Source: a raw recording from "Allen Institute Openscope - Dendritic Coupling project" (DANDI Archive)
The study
Awake, head-fixed mice, free to run on a wheel, watch habitual or pattern-violating visual stimuli while two depths of visual cortex are imaged together, to test whether coupling between apical dendrites and somata depends on how well input matches predictions.

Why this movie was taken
One of many sessions; the excerpt was not chosen for its content and may be uneventful. Male mouse 660986 (Rbp4-Cre;Camk2a-tTA;Ai93, 92 days), primary visual cortex, GCaMP6f in layer 5 pyramidal neurons (brighter when calcium rises with activity). Left: nominal depth 16 µm, aimed at apical dendrites. Right: 350 µm, aimed at cell bodies. Bright cells can ghost at the same spot in the other panel. Two-photon, 9.5 Hz, 3 raw frames averaged per frame (about 0.32 s); 0 to 50.17 s. Motion-corrected and denoised by the authors; fixed contrast set separately per panel, gamma 0.7; scale not recorded. Movies, with 1 s blanks between: 'worms' forward 0.8–9.8 s; 'flower' forward 10.8–19.8; 'Touch of Evil' reversed then forward 20.8–29.8, forward then reversed 30.8–39.8, forward 40.8–49.8. Running (2.5 s means): 0–19 cm/s until 10 s, then 27–69.

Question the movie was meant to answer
How does activity at each depth vary over time, and does it relate to forward or reversed movie playback or to running?

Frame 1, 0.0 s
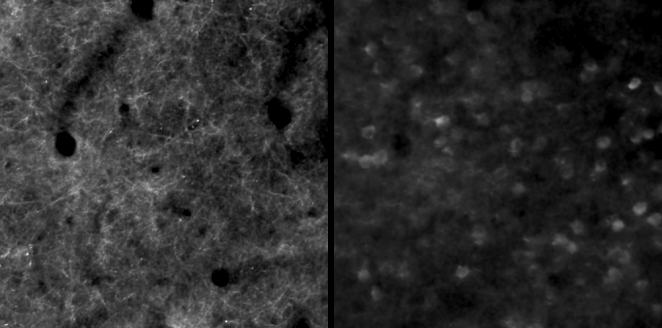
Layer 5 pyramidal neurons span the depth of the cortex. Their cell bodies collect feedforward and local input and fire the output spikes, while each apical dendrite climbs to layer 1 and branches into a tuft that receives, as known from other work, much long-range feedback. Calcium enters the soma mainly with spikes, and the tuft through back-propagating spikes, dendritic spikes and NMDA receptors, so GCaMP6f reports related but separable events at the two depths. The experiment asks whether this coupling shifts when a movie follows or breaks an expected order, and running may alter the gain of both compartments.

In the superficial plane, GCaMP-filled processes form a dense mesh of fine, crossing dendrites, probably with some layer 5 axons mixed in, interrupted by unlabelled blood vessels and their shadows. In the deep plane, scattered somata appear, many as rings because the indicator is largely excluded from the nucleus.

The first movie has not yet started. Most somata are dim and only a few stand out, including one in the close-up, which fits sparse activity. One frame cannot separate recent spiking from high indicator expression, however, and the separate contrast settings rule out comparing brightness between depths.

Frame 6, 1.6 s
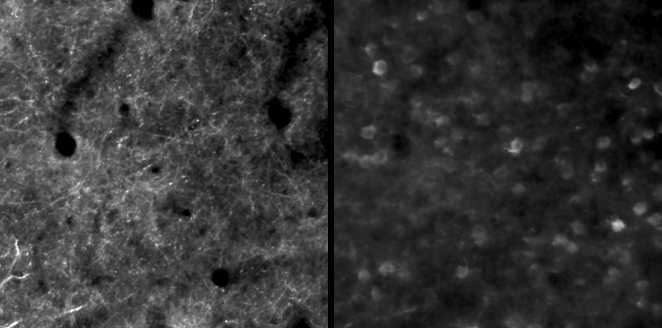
The network moves from quiet to active within about 0.8 s of 'worms' starting at 0.8 s, at both depths. Little changes through 0.9 s. From 1.3 s the whole superficial mesh brightens, reaching about a fifth above its pre-movie level by 1.6 s, probably because many weakly active dendrites and axons rise together. Scattered puncta stand out within it, probably spines or axonal boutons receiving or carrying input, and one central soma begins to rise. By 1.6 s a few other somata have brightened sharply, which fits bursts of spikes, while a few superficial dendrites light up along continuous, branched lengths. Calcium filling a whole branch within one averaged frame points to a regenerative event, either a dendritic spike or back-propagating spikes, rather than isolated synaptic input. These branches cannot be assigned to the active somata.

The timing suggests a visual onset response. Running averaged 0 cm/s over these first 2.5 s, so locomotion is an unlikely cause, although one onset cannot exclude spontaneous activity. Of the somata bright at the start, one faded by 0.6 s, consistent with a decaying transient, whereas another stayed steady, more like high baseline fluorescence.

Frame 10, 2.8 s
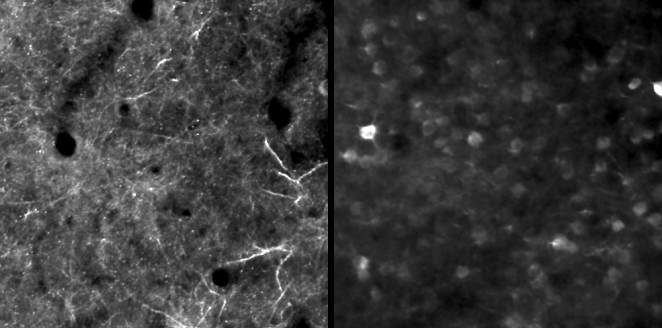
Layer 5 activity broadens while 'worms' plays: small groups of neurons fire in turn on top of a population signal that is still climbing, with the fine mesh now about a third above its pre-movie level. The branches lit at 1.6 s have faded by 2.2 s as another cluster of tuft branches fires, and that cluster is itself dimming by 2.8 s. At 2.5 s two further groups of branches flare within one frame. Their forks brighten along long stretches with no visible spread, which favours calcium entry across much of each local arbor, by back-propagating or dendritic spikes.

Somata also take turns. One active at 1.6 s stays bright until 2.2 s and then drops, while another jumps at 2.5 s, its proximal dendrites visible, probably after a burst. It coincides with the tuft flares, but 0.32 s frames cannot show which led, and nothing traces them to one cell. The faint round body at the superficial edge is probably a ghost of the very bright deep soma at the matching spot.

These staggered starts fit varied tuning to movie content better than onset alone. Running averages 19 cm/s from 2.5 s after a still start, however, so locomotion may be adding to the rise.

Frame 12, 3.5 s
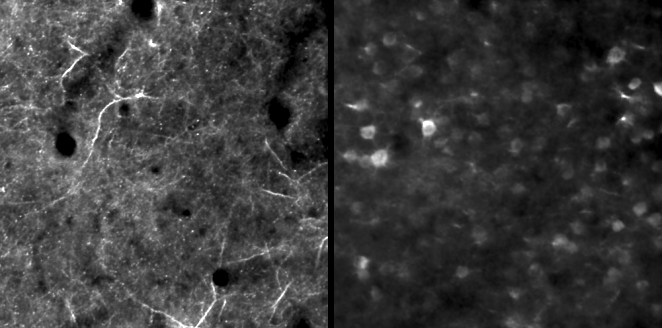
Layer 5 reaches its strongest activity so far, with about ten somata, many tuft branches and the surrounding mesh all raised together at 3.2–3.5 s. Within that swell, cells still differ. The soma that jumped at 2.5 s dims steadily through 3.5 s, as expected when spiking slows and calcium is cleared, although indicator kinetics also shape the decline. One neighbour turns on by 3.2 s, and a second stays dim until it jumps at 3.5 s. Even close neighbours are therefore not firing as a unit, probably because their inputs or tuning differ.

In the tuft plane, a long curved dendrite is silent at 2.8 s, lights along most of its length by 3.2 s and strengthens everywhere by 3.5 s. This simultaneous rise fits a regenerative event repeated or sustained over two frames, with no sign of slow spread. Near the vessel, the fork that flared at 2.5 s fades by 3.5 s, but an adjacent branch peaks at 3.2 s. Separate cells are the likelier reason, because events confined to one tuft branch were rare in layer 5 of V1 (about 3%; PMC6974354).

The peak falls in the 2.5 s when the mouse averaged 19 cm/s, so running, movie content or both could drive it.

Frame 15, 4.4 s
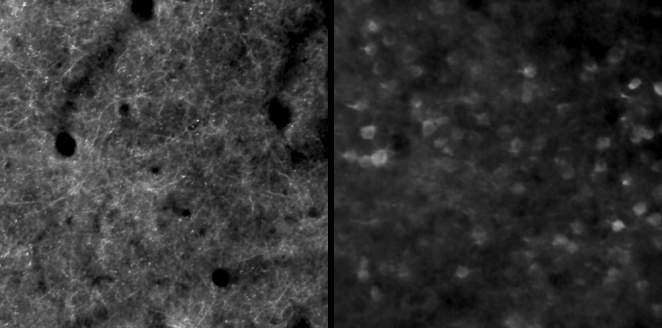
The tuft plane falls into a lull while 'worms' is still playing, so this is not a response to the movie ending. Nearly every branch lit at 3.5 s is faint by 4.4 s, and no comparably bright arbor replaces them. The forked branches at the lower edge lose most of their signal by 3.8 s, whereas the long curved dendrite and the branch beside the upper vessel stay bright until then and fade by 4.1 s. These staggered endings support separate events. The fine mesh between them dims as well, from nearly 40% above its pre-movie level at 3.2 s to under 20% by 4.4 s, so the shared population drive is falling along with the dendritic events. Adaptation to the movie or the end of the brief run could explain this; running is known only as 2.5 s means.

The somata do not all follow the tufts. The large one in the left cluster peaks at 3.8 s, as many branches dim, then decays by 4.4 s, while the soma that fired at 2.5 s keeps dimming. Two others brighten modestly by 4.4 s. Somatic spiking therefore continues without an obvious tuft flare in view, although these cells' own tufts may lie outside the imaged plane. A neighbour holds steady, more like high baseline fluorescence.

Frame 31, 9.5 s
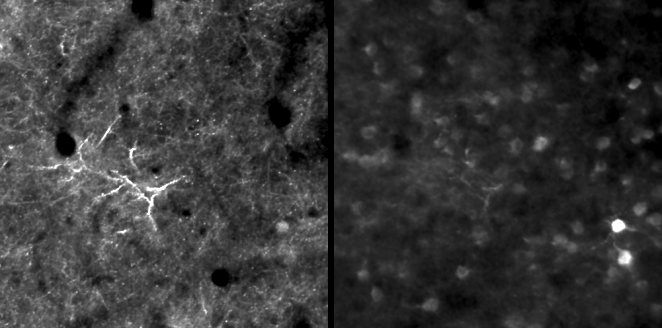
The tuft plane breaks its lull with brief, widespread dendritic events, while layer 5 somata keep firing in rotation. By 6.0 s the long curved dendrite and the vessel-side branch that fired at 3.5 s fill again, so the same arbors are being re-used, and they fade by 6.3 s. At 6.6 s a different scatter of short branches flares and is gone by 6.9 s. Several somata brighten with this second set, so some somatic and tuft activity rises together here. One soma near the lower edge then fires by 7.9 s, a proximal process visible, with the tufts quiet.

Between 8.8 and 9.5 s a much larger forked arbor lights along many branches, suggesting strong dendritic spiking or back-propagating bursts, probably in one or a few cells. The matching faint branches among the somata are probably its ghost. Two neighbouring somata become very bright in the same frames. One had peaked at 5.0 s and decayed, without a tuft flare, so it is probably bursting again; its partner newly joins. They could share input with the arbor or own part of it, but nothing traces the connection. This precedes 'worms' ending at 9.8 s, so offset cannot be the trigger; running, which had resumed at a mean of 13 cm/s, cannot be excluded.

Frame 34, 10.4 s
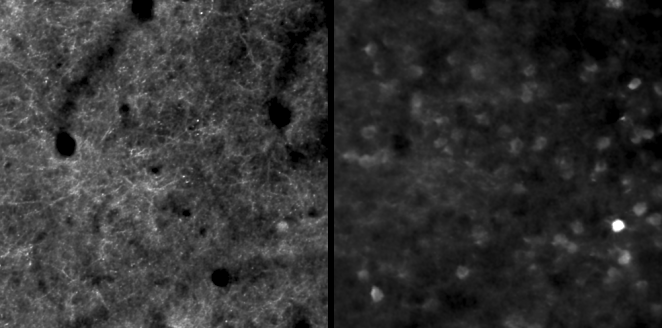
The large tuft event ends as 'worms' gives way to the blank, while some layer 5 somata stay active. The arbor's main fork has already dimmed by 9.8 s. Its hooked side branch and a nearby straight branch hold their calcium longer, then fade by 10.1 s, and little stands out by 10.4 s. This fits GCaMP6f decay after a brief burst, with the uneven fade probably reflecting branch thickness, local calcium entry or more than one cell. The fine mesh keeps its structure, so the dendrites lose signal rather than leave the plane. The mesh itself also falls by about 7% between 9.8 and 10.4 s, suggesting that weak activity across many processes drops when the movie stops.

Of the two bright neighbouring somata, one dims from 9.8 s while the other stays very bright, so their shared activation was brief. A lower soma rises by 9.8 s, peaks at 10.1 s and then eases. Probable spiking therefore continues into the blank, though a late movie response, an offset response and running remain inseparable.

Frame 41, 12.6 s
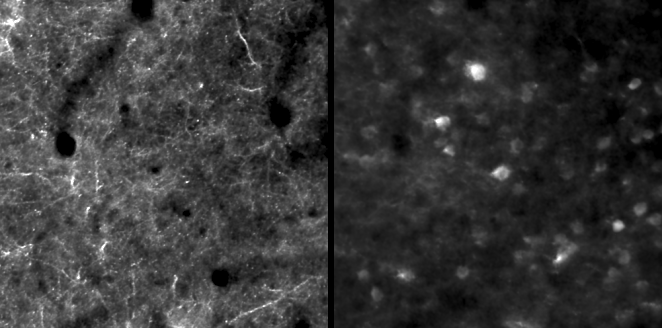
Layer 5 neurons respond to 'flower' in two stages: a modest diffuse rise soon after it starts at 10.8 s, then broad, staggered firing at both depths more than a second later. The superficial mesh brightens by nearly a tenth between 10.7 and 11.7 s, consistent with weak onset drive shared by many processes, while by 11.0 s only one soma has clearly risen. It decays through 12.0 s, then rises again to a higher peak by 12.6 s, as expected from two separate bouts of spiking. A smaller soma jumps by 12.0 s, a neighbour by 12.3 s, and a central cell with others lower in the field by 12.6 s. Nearby ring-like somata stay steady, so a depth shift is unlikely to explain this.

A short tuft branch lights at 12.0 s and fades as several distant dendrites flare at 12.3 s, with more joining by 12.6 s. Their separation suggests multiple cells sharing a drive, probably through back-propagating or dendritic spikes. The faint line in the deep plane is probably a ghost of one of these dendrites.

The delay of the strong events argues against onset as their only cause. Movie content, or arousal with the faster running, fits better, but the two overlap here.

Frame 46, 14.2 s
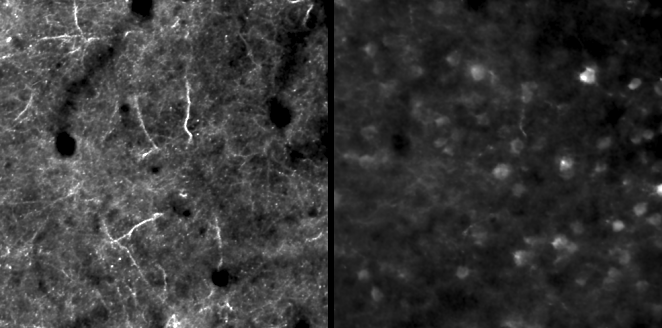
Recruitment during 'flower' continues as a relay, with the 12.6 s responders falling away and new cells and tufts replacing them. The upper, left and central somata dim together through 13.3 s, as expected when a brief bout of spiking ends and calcium clears. A soma in the lower right cluster then rises from 13.6 s and peaks near 13.9 s. Another, toward the upper right, starts at 13.9 s and is very bright by 14.2 s, when two more join abruptly.

The tufts turn over just as fast. One long branch fires at 12.9 s and peaks at 13.3 s. A radiating arbor beside the vessel then fills within one frame, holds through 13.6 s and fades, probably one cell's tuft branching from its trunk. By 14.2 s many separate dendrites flare.

That final wave coincides with the new somatic activity, suggesting shared drive from movie content or running, but no dendrite can be matched to a soma. The thin lines among the somata at 13.3 and 14.2 s sit where superficial dendrites are bright, so they are probably ghosts.

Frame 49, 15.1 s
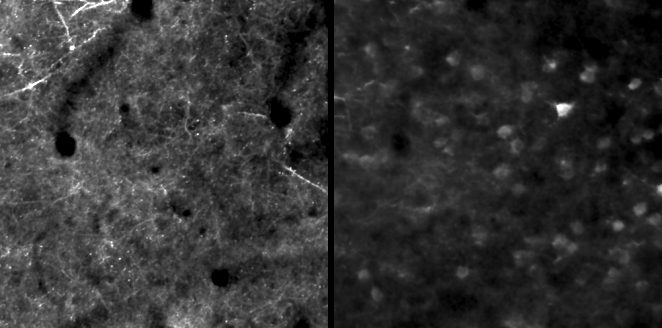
The layer 5 relay turns over again in mid-'flower': one group of tufts shuts down as another fires nearby, and new somata take over. The dendrites active at 14.2 s do not end as one. Those in the middle of the field hold their calcium through 14.5 s and are faint by 15.1 s, while the branches near the upper left vessel have already halved by 14.5 s, so separate cells or local events are likely. By 14.8 s a forked arbor lights up beside that vessel, and a long dendrite next to it builds through 15.1 s, either from renewed dendritic or back-propagating spikes or from a second cell. A branch near the right vessel also builds over these two frames.

One pyramidal soma is barely active at 14.2 s, rises slightly at 14.5 s, then jumps and keeps climbing to 15.1 s, with calcium in its proximal dendrites, probably from sustained bursting. Another peaks at 14.5 s and decays, and a central cell joins only at 15.1 s. Steady neighbours argue against a depth shift.

The thin line among the somata fades with its superficial counterpart, supporting the ghost reading. Tuft and somatic onsets again overlap at 14.8 s, but no pairing can be traced.

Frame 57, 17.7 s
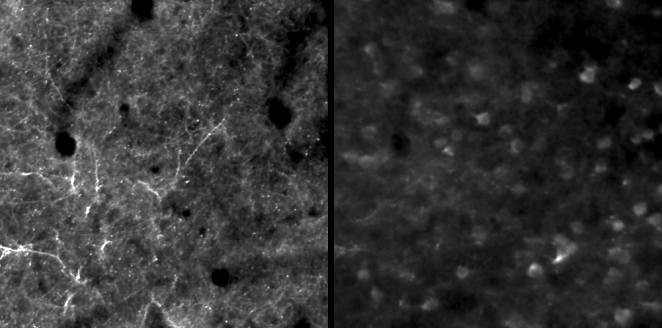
Layer 5 somata and tufts fall partly out of step during 'flower': cell bodies keep relaying activity through a relative tuft lull, then several tufts flare together. The pyramidal soma bright at 15.1 s has dropped by 16.1 s. A nearby cell jumps at 15.5 s and fades by 17.4 s, a third fires by 16.1 s with a proximal dendrite visible, and a lower soma rises from 16.1 s to strong calcium at 16.4–16.7 s. Their abrupt rises and slower declines fit brief bursts followed by calcium clearance and indicator decay.

The upper left arbor is largely quiet by 16.1 s, and only a modest branching dendrite is active from 16.4 to 16.7 s. At 17.7 s several separated dendrites fill within one frame, probably through dendritic or back-propagating spikes in one or more cells. One elongated soma brightens clearly with them. It also fired with some of these same branches at 12.6 s, so they may be its own tuft, lying well to one side, or share its input; the other branches' somata may be out of view. Running was fast throughout this stretch, so sustained locomotion alone cannot set these onsets; movie content or brief arousal changes may.

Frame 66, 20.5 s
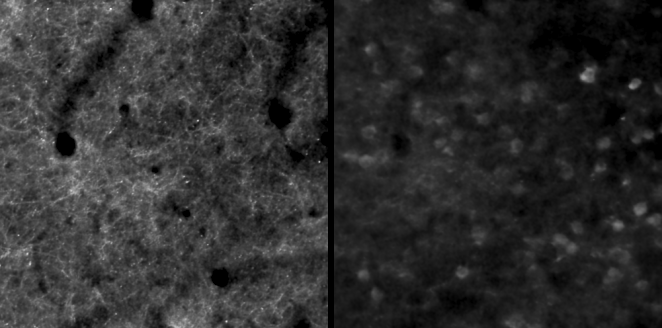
The tuft plane produces two separate waves of calcium late in 'flower', then falls nearly silent in the blank. Dendrites active at 17.7 s remain filled at 18.3 s, dim together by 18.6 s and are almost gone by 18.9 s, fitting a brief shared drive followed by clearance. From 19.2 s other branches beside the upper left vessel and a long dendrite at the left edge are bright. The vessel-side branches are the same ones that fired at 14.2 s, so this arbor is active a second time. All have faded by 20.2 s.

The elongated soma peaks around 18.3 s and decays slowly. An upper right soma jumps at 19.2 s, in the same frame as the vessel-side branches, just as it did at 14.2 s; they may be one cell or share input. It stays intense into the blank, then falls by 20.5 s, probably after a burst. A thin deep process at 19.6 s lacks a clear superficial match, so it may be a real basal or oblique dendrite.

The second wave is already visible just before 'flower' ends, arguing against an offset trigger. In the blank the whole mesh then drops by about 13% within a second, despite fast running. Locomotion alone therefore does not sustain activity, and the movie probably contributes.

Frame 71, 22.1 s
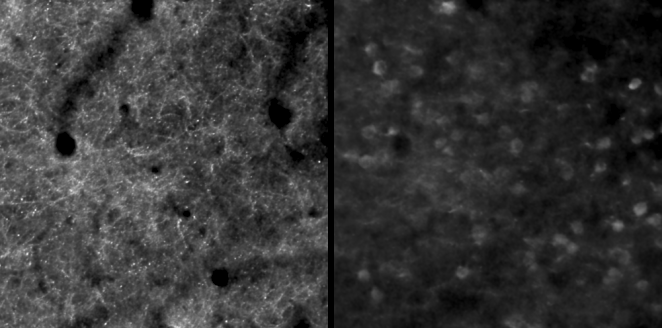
Layer 5 responds soon after the reversed 'Touch of Evil' clip starts at 20.8 s, mainly as a diffuse rise across the superficial mesh, with few strongly firing cells and no large arbor event. The mesh begins to brighten by 21.1 s and is about 15% above its blank level by 22.1 s, and the deep background rises with it. One upper left soma is a dim ring through 20.8 s, rises by 21.1 s, peaks at 21.5 s with a proximal process visible, and falls sharply by 22.1 s, as expected after a brief burst. A soma at the upper edge brightens by 21.5 s and stays active, while the upper right cell continues decaying from its earlier bout.

Thin processes flare among the somata at 21.5–21.8 s without clear superficial matches, so they are probably local dendrites rather than ghosts. By 21.8–22.1 s, scattered superficial puncta and a few short segments brighten, probably boutons or spines carrying distributed input.

The diffuse rise follows this onset much as it followed the starts of the two forward clips, so a visual onset response is likely and reversal is not needed to explain it. Few somata burst, and most of the others hold steady.

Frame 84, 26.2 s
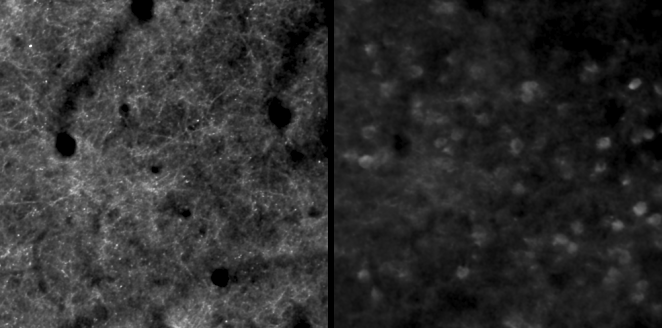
Layer 5 activity in this clip comes as a prompt tuft flare, a group of somatic bursts and a second tuft flare, before both depths quieten. At 22.4 s several separated dendrites fill within one frame, as the mesh reaches its peak for the clip and an upper left soma starts to burst; the dendrites are faint again by 23.0 s. That soma peaks at 22.7 s and dims by 23.3 s. At 24.0 s a different cell touching it becomes bright. Below, another soma goes from a dim ring at 23.3 s to intense calcium, with proximal dendrites filled, at 24.0 s, and then fades steadily to 26.2 s, as expected from one large burst followed by clearance and indicator decay. These bursts differ even between touching cells, so inputs or tuning are probably individual.

Only modest tuft signals accompany the 24.0 s bursts. Separated dendrites light along their lengths at 24.6 s and fade by 25.2 s, and by 25.6 s one long, terminally branching dendrite fires on its own. These are probably dendritic or back-propagating spikes in cells whose somata are not identified.

If playback turns forward midway, near 25.3 s, both multi-branch flares precede it and no population surge follows, though the exact switch time is not given.

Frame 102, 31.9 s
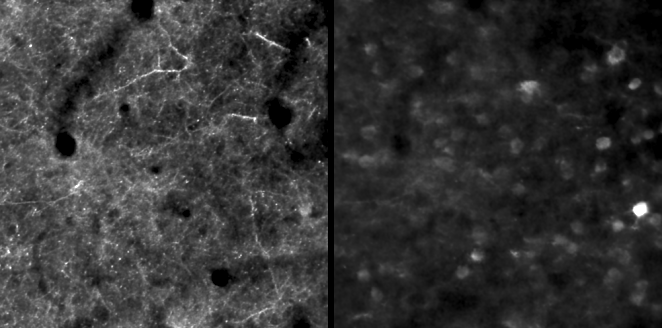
Layer 5 keeps firing in turn through the rest of the first 'Touch of Evil' clip, interrupted by one brief, widespread tuft event, and responds again when the next clip starts. At 26.5–26.8 s many separated dendrites flare and three separated somata burst in the same frames; the dendrites are gone by 27.4 s. As the lower right soma decays, its neighbour rises by 28.1 s, while another lower cell bursts at 28.4 s with little tuft signal. The neighbour partly declines, then becomes intense from 30.3 s with its proximal dendrites filled, probably from a second, stronger burst. The round superficial signal at that spot is probably its ghost.

That burst begins at about 30.0 s, just after the blank starts, so it is not an onset response; offset or spontaneous drive is possible. A beaded superficial process, probably an axon with active boutons, brightens with it, as it did weakly at 28.1 s, so the two may belong to one cell.

After the 30.8 s start the mesh rises by about 12%, and by 31.9 s a forked arbor and several distant dendrites fill as two upper somata brighten. Some deep lines match these dendrites and are probably ghosts. Forward playback thus evokes an onset rise much like the reversed start did, so reversal is not required.

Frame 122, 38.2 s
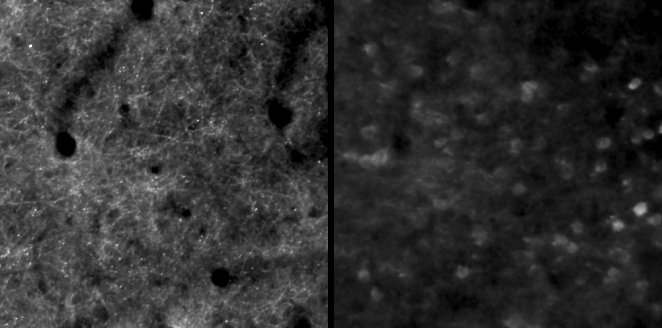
Layer 5 passes from the early tuft wave into a lull, then fires a brief burst at both depths. The forked arbor has faded by 32.8 s, when a thick left-edge dendrite and several distant branches fill instead, probably from dendritic or back-propagating spikes in other cells. A lower soma bursts in the same frames, reaching near-maximal calcium by 33.1 s. The tufts are mostly quiet from 33.8 to 36.6 s, apart from short segments at 34.7–35.0 s. One right-hand soma dims only gradually through 38.2 s, with a small fresh rise at 36.0 s. Its decay time of nearly 5 s, against roughly 0.5–1.7 s in other somata measured, suggests continued spiking, although slow clearance of a large calcium load is possible.

Activity returns at 36.9 s in branches toward the lower right, then at 37.2 s in a cluster of central branches, some of which also fired at 9.5–10.1 s during 'worms'. A soma beside the left vessel becomes intense with them, and the upper central cell, active at 31.9 s, fires again. All dim sharply by 38.2 s. Two deep threads match superficial branches and are probably ghosts; a third does not and may be a local dendrite.

If reversal begins midway, near 35.3 s, it brings no obvious surge by 36.0 s. The later burst could reflect reversed content, arousal or spontaneous activity.

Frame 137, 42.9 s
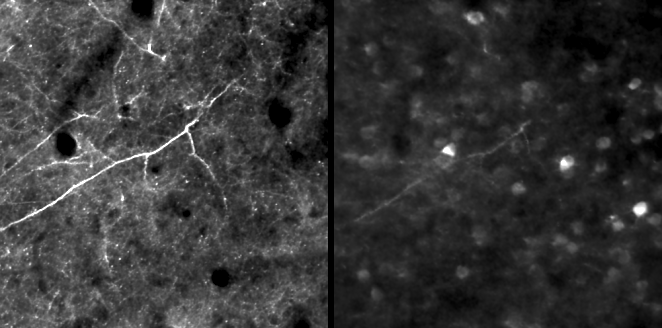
Layer 5 somata fire in separate bursts with little tuft involvement, then the forward clip brings a modest prompt response followed by a large dendritic event. Of two touching somata, the upper flares at 38.8 s and the lower peaks at 39.1 s, and both fade by 40.4 s. Only the lower one fires again at 42.9 s, so their shared activation was transient. The lower right soma that burst at 30.3 s becomes intense again from 40.1 s, before the clip starts at 40.8 s. It stays bright to 42.9 s, probably through continued spiking. The beaded superficial process that lit with it in the previous blank, probably an axon with active boutons, brightens with it again; they probably belong to one cell or share a drive active around movie offset.

An unbranched dendrite fires at 39.4–39.8 s. After onset the mesh rises by about 14%, and by 41.6 s a few separated branches flare, some of them seen at 36.9 s. A long, oblique dendrite remains faint until 42.3 s, then fills with its forks by 42.9 s as separate branches and three somata join. This fits dendritic or back-propagating spikes in several cells, possibly under shared drive. The matching deep lines are probably ghosts.

This larger wave trails onset by 1.5–2.1 s, so for it movie content or arousal fits better than onset alone.

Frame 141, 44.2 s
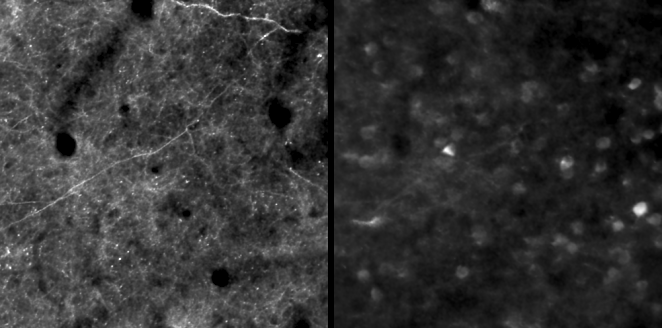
The large dendritic event winds down in mid-clip, so its ending cannot be an offset response, and a different tuft takes over almost at once. The fine branches around the left vessel lose most of their calcium by 43.5 s, while the thick oblique dendrite stays filled until then, dims by 43.9 s and is faint at 44.2 s. Thin branches probably clear calcium faster because of their high surface-to-volume ratio, though separate cells or later spiking in the thick dendrite could also explain the stagger. A branch at the right edge fires from 43.5 to 43.9 s. By 44.2 s a long dendrite at the upper edge flares, probably through a dendritic or back-propagating spike.

The three co-active somata also diverge: the middle one decays by 43.9 s, the triangular central one dims mainly at 44.2 s, and the lower right one, lit since 40.1 s, fades slowly but steadily while still bright, either with some continued spiking or through slow clearance. The deep line fades with the oblique dendrite, supporting the ghost reading. A short curved deep process brightens as that line fades, so it is probably a local dendrite.

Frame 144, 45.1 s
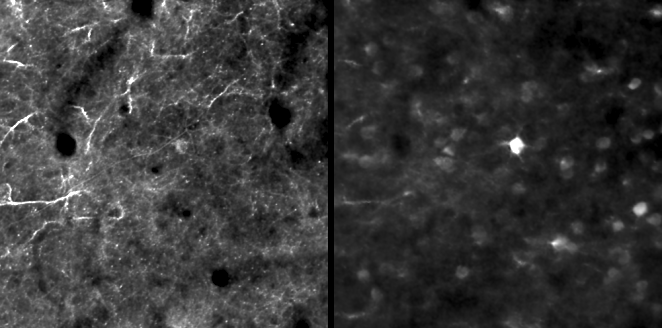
Layer 5 launches one of its most widespread tuft events of the recording, in two steps, as new somata burst. The upper-edge dendrite has lost most of its calcium by 44.5 s, when branches near the left vessel begin to rise. By 44.8 s many separated segments are bright, and by 45.1 s a thick, forked dendrite below that vessel, silent since 33.8 s, fills along its length with several neighbours. Its companions, including a small hooked process and a branch beside the vessel, are the same ones that fired with it at 33.1 s, so this group probably belongs to one cell or a tightly coupled few. The remaining scatter suggests dendritic or back-propagating spikes in several cells, possibly under shared drive.

The triangular soma keeps fading as two neighbours rise modestly at 44.5 s. A central soma, faint then, is intense by 44.8 s and has filled proximal dendrites, probably from a strong burst. A lower soma joins at 45.1 s, in the same frame as the thick dendrite, just as it did at 32.8 s, which makes it a candidate owner. The 0.32 s frames cannot say which led. Deep lines at the left edge and a superficial spot over the central soma are probably ghosts.

Some 4 s into continuous forward playback, movie content or arousal fits better than clip onset.

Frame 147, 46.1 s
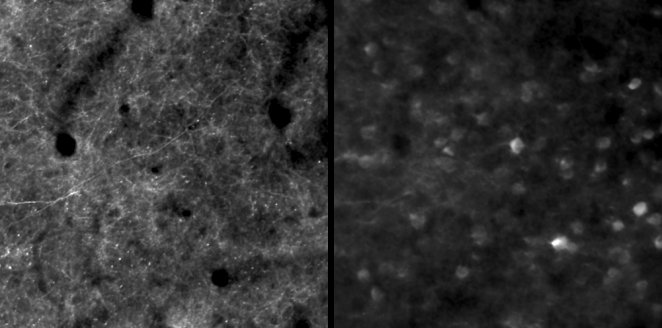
The widespread tuft event shuts down within about a second while layer 5 somata continue, all in mid-clip, so movie offset cannot have ended it. The dendrites fade in sequence. Branches above and left of the vessel are already dimming at 45.4 s, while the thick forked dendrite, the branch beside the vessel and a small hooked process hold their calcium or brighten slightly. By 45.8 s mainly the first two remain, and by 46.1 s only a faint trace of the thick dendrite is left. Later recruitment, slower clearance from thick branches, or both could explain this order. A fine process crossing the same area stays steady, arguing against a depth shift.

The central soma decays from 45.4 s and loses its proximal dendrite signal, fitting a finished burst. The lower soma instead strengthens at 45.4 s and remains intense, probably still spiking without its tuft visible, and a right-edge soma joins by 45.8 s. The deep line and superficial spot fade with their counterparts, supporting both ghost readings.

